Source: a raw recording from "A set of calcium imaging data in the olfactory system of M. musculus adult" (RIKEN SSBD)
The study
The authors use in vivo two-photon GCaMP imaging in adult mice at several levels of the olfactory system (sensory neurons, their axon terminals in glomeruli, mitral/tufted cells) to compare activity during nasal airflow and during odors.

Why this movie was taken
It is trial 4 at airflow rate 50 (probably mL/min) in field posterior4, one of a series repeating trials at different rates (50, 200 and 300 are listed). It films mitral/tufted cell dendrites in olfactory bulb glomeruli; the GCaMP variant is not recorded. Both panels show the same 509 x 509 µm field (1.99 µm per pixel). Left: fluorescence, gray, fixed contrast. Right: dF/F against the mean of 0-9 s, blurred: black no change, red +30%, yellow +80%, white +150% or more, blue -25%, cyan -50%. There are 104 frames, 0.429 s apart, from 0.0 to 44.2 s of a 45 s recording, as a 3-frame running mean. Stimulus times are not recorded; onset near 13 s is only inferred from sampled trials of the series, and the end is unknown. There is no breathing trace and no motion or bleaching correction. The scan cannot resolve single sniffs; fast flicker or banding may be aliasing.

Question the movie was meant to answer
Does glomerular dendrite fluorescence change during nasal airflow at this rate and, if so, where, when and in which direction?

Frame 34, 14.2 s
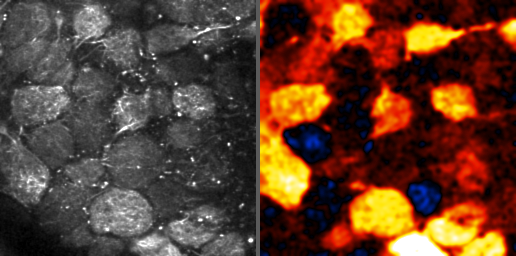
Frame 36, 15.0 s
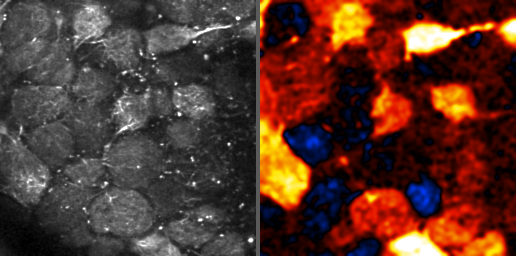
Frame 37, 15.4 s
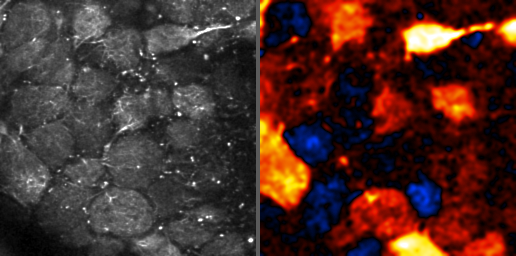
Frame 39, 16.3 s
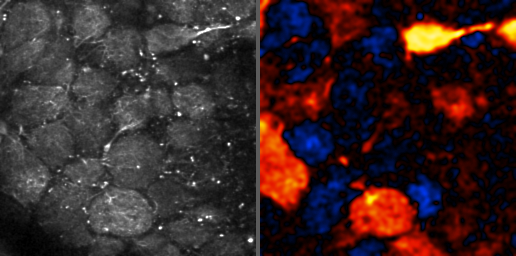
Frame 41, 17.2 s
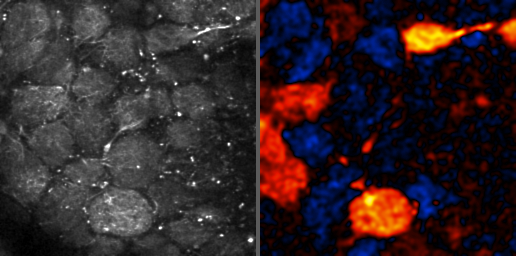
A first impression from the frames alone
Two separate glomerulus pairs repeat the same motif: one tuft dips while its longer-lasting neighbour is still high, then regains calcium as that neighbour fades. Frames: by 15.0 s the large rebounding glomerulus has fallen sharply while the edge-cut one is still near its peak; it rises again by 16.3-17.2 s as the edge-cut one collapses. The early packed-side responder also falls by 15.0-15.4 s while its large neighbour stays high, then recovers at 17.2 s as that neighbour declines. The notes treat these rebounds as separate events. Inference: each slower channel may transiently inhibit the faster one, giving directed interglomerular gating. Renewed sensory input or intrinsic feedback would look similar. The corner neighbours fall without rebounding in the same way, so the rule is not general.

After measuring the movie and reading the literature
Two glomeruli dip and recover during gentle airflow
During gentle nasal airflow, two of ten excited glomeruli in one field of a mouse's olfactory bulb brighten, dip within about two seconds and brighten again in all four repeats, but their recovery does not reliably follow the fading of the unit next door, so neighbour-to-neighbour control is not supported.

What cannot be tested comes first: there is no image of the sensory terminals, no blocking of inhibition, no breathing trace and no stimulus clock. So cause is untested, and everything below is one field in one animal.

What is seen is solid. Gentle airflow excites ten measured glomerular tufts. Most brighten and fade. Two, A and C, brighten, dip within about two seconds and brighten again, in 4 of 4 trials at this rate; a third, E, just meets the criterion in 1 of 4 and the other seven in none. In this movie A falls from +117% to +35% and regains about +72%; C falls from +94% to +16% and regains +39%. Drift, clipping and light spill are too small to explain it. Frame averaging could blur the dip but not make a falling trace rise.

The reader proposed that slower neighbours, B for A and D for C, hold them down. The order of events fits: A's dip leads C's by a frame, as B's half-fall leads D's. But almost every excited tuft is fading then, and A's recovery is as well anticorrelated with remote tufts as with B. A, C and suppressed L recover together.

Changing the flow decides most of it. With D matched at 20-50% after its peak, C averages +28 to +61% in the four gentle trials but -4% at rate 200. At 300, C rises while D is still above +60%. So D's fading is neither enough nor, at 300, needed for C to recover. For B and A the evidence is mixed. B stays high and A low at strong flow, as gating predicts, and B is the least bad single predictor. Yet with B matched, A is lower at strong flow, and it exceeds baseline only 1.7 and 4.7 s after B is gone. The end of flow may explain that delay. Only 2 of 4 adjoining fast/slow pairs show the motif.

A shared, flow-dependent course is the better account, at about 55%: adaptation or broad inhibition, with a late phase only at weak flow. Against it, A and C part company at rate 200 (r -0.95) and recover at different times after strong flow. Separate intrinsic adaptation in each tuft remains open at about 25%.

The source paper could not be read. The nearest paper opened, PMC8059884, already reports adapting and biphasic glomerular courses that change with odorant strength. What is left as new is this particular shape under weak plain airflow, and its absence in 2 of 2 stronger-flow trials.

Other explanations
1. Pairwise gating by the slower adjoining tuft. As a rule for both pairs: about 3%. D-to-C came out against it (points 3 and 4), and of four adjoining fast/slow excited pairs judged by eye (A-B, C-D, I-B, I-J) only 2 of 4 show the motif; I never rebounds early (0 of 4 trials). B-to-A alone: about 10%. For: B stays high at 200/300 and A stays low, the order is right, and B is the least bad predictor. Against: with B matched at 100-200% A is +40 to +58% at rate 50 (only 1-2 frames per trial) but +15% at 200 and -4% at 300; B's small wobbles go with A's, not against (r 0.57, 0.48); A exceeds baseline only 1.7 s (200) and 4.7 s (300) after B is gone. End of flow could explain that delay, so this is not excluded.
2. Late or slowly recruited sensory input at weak flow: plausible, about 25% of the 55%. For: A and C are stimulus-locked and lose the late phase when flow rises. Against: L, not excited early, partly recovers in step. Not testable here.
3. Broad inhibition growing with flow, perhaps driven by the slow tufts as a group: about 30% of the 55%. For: C falls to -20% at 300, L stays near -25% at both high rates, and many glomeruli rise after flow. Against: no single-tuft linear fit transfers across rates; the group version was not fitted; K, adjoining C and D, does not recover consistently.
4. Intrinsic adaptation and feedback separately in A and C, similar by coincidence: about 25%; cannot be told apart from 2 and 3 here.
5. Motion, spill, clipping, averaging or indicator artefact as the whole cause: under 5%.

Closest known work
Nearest opened: PMC8059884 (passages). Glutamate onto mitral/tufted dendrites shows adapting, facilitating, suppressive and biphasic courses that differ by glomerulus and change with odorant concentration; glutamate and calcium are highly correlated. Same: slow, glomerulus-specific, strength-dependent dynamics. Differs: odorants rather than plain airflow. Left as new: the particular peak-dip-plateau in A and C under weak airflow and its loss at higher flow.
PMC3027679 (passages): nasal flow rate reshapes rat mitral/tufted odor responses, and deodorized airflow changes spontaneous activity. Differs: electrophysiology, no map.
PMC6367436 (passages): strong lateral inhibition comes from few, unorganized surrounding glomeruli, weak inhibition from many. Bears on the mechanism; differs: optogenetics and spikes.
PMC3610170 (passages): mitral/tufted GCaMP2 dynamics; sniff bursts change activity without odor. No such pairs in passages read.
PMC11908152 (abstract only): intra- and interglomerular inhibition proposed for non-monotonic mitral/tufted responses.
PMC4633092 (Banerjee 2015): not available; known here only from a reference list.

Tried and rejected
Spill: far and near halves of A and C behave alike. Drift and duplicates and clipping: too small. Averaging: the 3-frame mean can blur or shallow a dip and shift its timing by about a frame, but positive averaging of a trace that only falls cannot create a later rise; exact dip depth and latency are limited by it. Detector offset is not subtracted and gamma was inverted by us, so percentages are approximate; neither makes a dip in one tuft and not another. Aliased sniffing cannot be excluded for small wobbles.
Rebound timing against neighbour half-fall across trials: undecided; D's half-fall spans 0.46 s, C's half-rise 0.20 s, n = 4, without following it. Level correlation as proof of pairing: rejected as non-specific. Single-neighbour linear fits: over-predict A and C at both high rates for all 8 candidates. The A-C detrended r of -0.95 at 200 rests on 17 autocorrelated samples; it is reported as against a shared course. Not run: fit on the summed slow tufts; 200 trials 2 and 3 (movie limit reached).

